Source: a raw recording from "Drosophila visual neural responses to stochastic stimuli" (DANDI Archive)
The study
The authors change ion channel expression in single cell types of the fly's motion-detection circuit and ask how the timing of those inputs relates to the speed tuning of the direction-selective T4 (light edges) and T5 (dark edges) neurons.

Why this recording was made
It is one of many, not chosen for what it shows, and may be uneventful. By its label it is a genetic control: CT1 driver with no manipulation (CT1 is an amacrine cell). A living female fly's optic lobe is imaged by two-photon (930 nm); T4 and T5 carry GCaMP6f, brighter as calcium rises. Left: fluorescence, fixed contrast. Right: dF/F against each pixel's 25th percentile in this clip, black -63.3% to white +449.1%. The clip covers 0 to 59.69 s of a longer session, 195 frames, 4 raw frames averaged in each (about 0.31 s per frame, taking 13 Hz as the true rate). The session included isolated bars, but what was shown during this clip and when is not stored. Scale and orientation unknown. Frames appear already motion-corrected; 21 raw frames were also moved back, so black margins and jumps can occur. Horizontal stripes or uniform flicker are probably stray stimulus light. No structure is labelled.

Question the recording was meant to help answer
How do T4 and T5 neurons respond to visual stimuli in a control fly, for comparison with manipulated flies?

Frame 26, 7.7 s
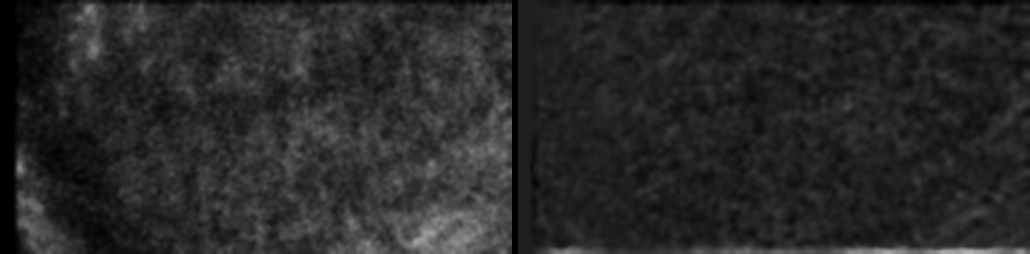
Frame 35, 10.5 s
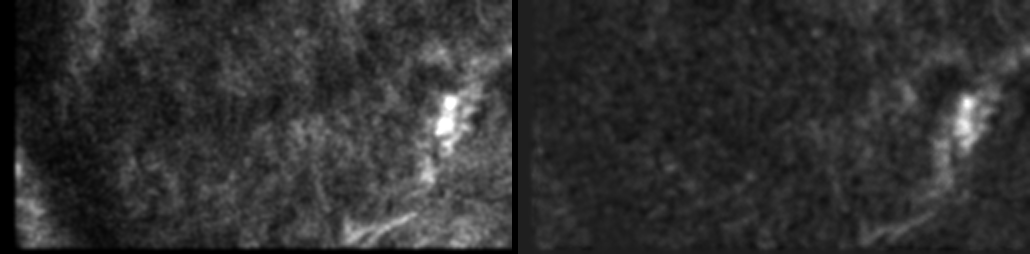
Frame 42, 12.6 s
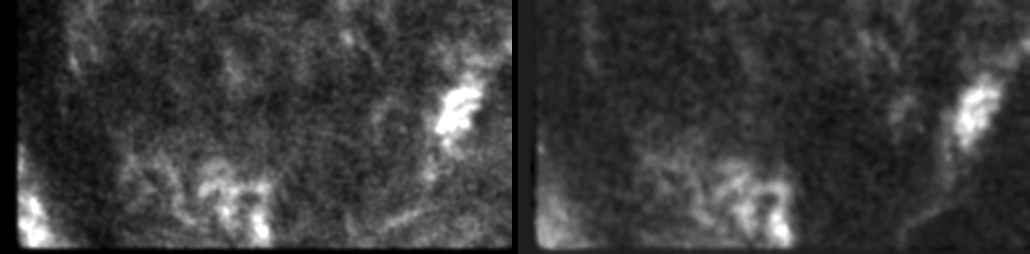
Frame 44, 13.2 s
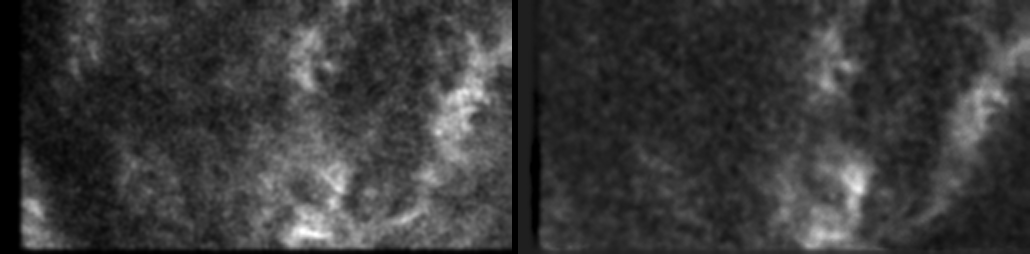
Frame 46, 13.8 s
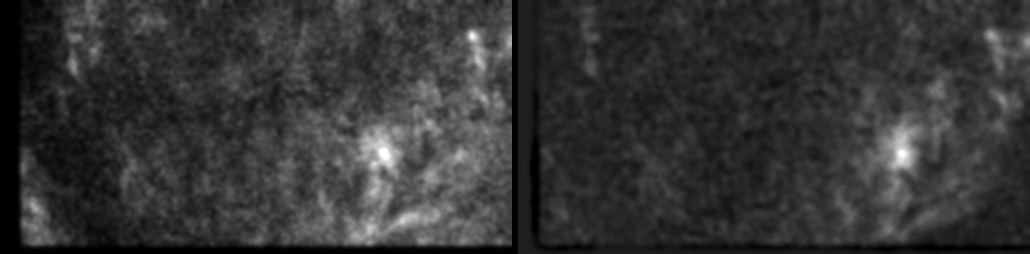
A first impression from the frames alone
The 'held' first cluster may be a slow, compressed wave rather than a stationary response. Seen: the response starts as a narrow column at 10.2 s, is broader and extends away from the dim zone by 11.7 s, and its brightest part has shifted further that way by 12.6 s. By 13.5-13.8 s the remaining beads are at the edge of the imaged area. On its return, the narrow column of 58.8 s is broader in the same direction by 59.7 s. This revises my notes, which called the cluster held in place. Inference: ordered recruitment, much slower than the wave beside it, could reflect a region where the retinotopic map is compressed, a different part of the arbor, or a slower stimulus.

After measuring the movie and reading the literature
Held response patch, not a travelling wave
In one fly, a bright patch of motion-sensing nerve cells switches on and stays in place for about three seconds, one side lighting a few tenths of a second late, and its later sideways shift comes while a separate sweeping response crosses the image.

Two tests this claim needs cannot be run: onset order in the unaveraged frames and comparison with the stimulus record. Two results also go against my reading: the right-hand beads lag more than simultaneous onset predicts, and the fit to a single fixed pattern is slightly worse than simultaneous onset predicts.

T4 and T5 cells each see a small part of the visual field. A moving edge can therefore light a travelling band of cells, while a local stimulus lights a fixed patch. The question was whether the first bright patch in this control fly travels slowly.

The patch begins as a narrow core at about 9.2-10.2 s and broadens over the next second. In 2 of 2 visits the right-hand beads reach half-maximum after the core, by 0.46 and 0.22 s. Part of the reader's observation is therefore there.

It is not a travelling band. The core stays bright for about three seconds while the edge fills, and in the second visit the centroid does not drift outward. One fixed pattern explains about 96-97% of the signal; simulated travelling bands reach at most 91%. However, beads that switch on in order and then stay on would give a similar value, so ordered recruitment is not excluded. Whether it is slower than the neighbouring sweep depends on the measure: the whole-patch slope is similar to the sweep's, the core-to-right lag implies two to four times slower.

The larger shift, strongest at 13.2-13.8 s, is loss of the held pattern with new signal to its right, while a sweep crosses the image. I infer a second stimulus, but this is untested.

All five movies show an early response that returns in the same place near 58 s, weakly in one. Only three of five show a clear sweep at about 12 s, and strongly repeatable onset order was found only in this fly.

The processing matters. Averaging to 0.31 s makes the lag only about one frame; display clipping of the core, smoothing and possible movement in depth could produce part of it. In-plane motion is too small for the late jump. The one-minute excerpt leaves the shift without a repeat.

The nearest paper opened, PMC5047565, maps localised T4/T5 activity during motion; PMC8769539 describes retinotopic order. The source paper could not be opened. All that is left as new is a small, unexplained lag in one patch of one fly.

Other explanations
1. Ordered recruitment that stays on (the reader's weaker reading): not excluded. Simulated ordered onset at 0.025-0.05 s/px fits the lag and the one-pattern fraction in both visits; the whole-patch slope (0.007-0.011) does not. About 0.25.

2. Travelling band, compressed map: against, core does not vacate and the one-pattern fraction is too high. About 0.04.

3. Unequal response speed or threshold of beads (T4/T5, layer), no ordered input: fits the lag scaling with rise speed; cell identity untested. About 0.45 for the lag.

4. Display clipping, averaging and axial motion: clipping reproduces onset-map repeatability and part of the lag; the common dip at fr 40 and blur at fr 44 could be axial movement, which cannot be measured in one plane. About 0.25 for the lag.

5. In-plane drift: about 1 px, too small for the late jump.

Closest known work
Nearest opened: PMC5047565 (passages): T4/T5 terminals in the lobula plate, calcium maps of localised activated regions during 4 s of grating motion. Same: localised response over seconds. Differs: GCaMP5, known stimulus; the passages read give no onset order within a region.

PMC8769539 (passages): GCaMP6f in T4/T5 terminals, moving edges, retinotopic organisation. Same: explains why a moving edge can give a sweep. Differs: passages read concern direction tuning, not onset order in a held patch.

PMC6917495 (passages): T5 whole-cell responses to bar flashes. Same: stationary bars drive T5. Differs: voltage, single cells.

PMC12488493: seen only as a search abstract, not opened.

Left as new: only the few-tenths-of-a-second lag in one patch of one fly.

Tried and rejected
- First registration call failed; replaced by cross-correlation, where a known (2, -3) px shift changed the result by (2.0, -3.0).
- Onset window fr 26-43 gave a steeper gradient (0.019 s/px, rho 0.71); including the second response inflates it, so fr 26-38 was used (0.008-0.013 s/px; rho 0.22-0.42; interval includes zero in 2 of 3 registrations).
- My first version said held-then-sweep in 5 of 5 and 'no slower than the sweep'; the checks did not support either, and both are withdrawn.
- One-pattern fit alone does not exclude sustained ordered onset.
- Other activity in this area (fr 74-85, 112-130, 153-160) differs in pattern and was not counted as a repeat.
- Not run: unaveraged frames and stimulus log are unavailable; axial motion cannot be measured.

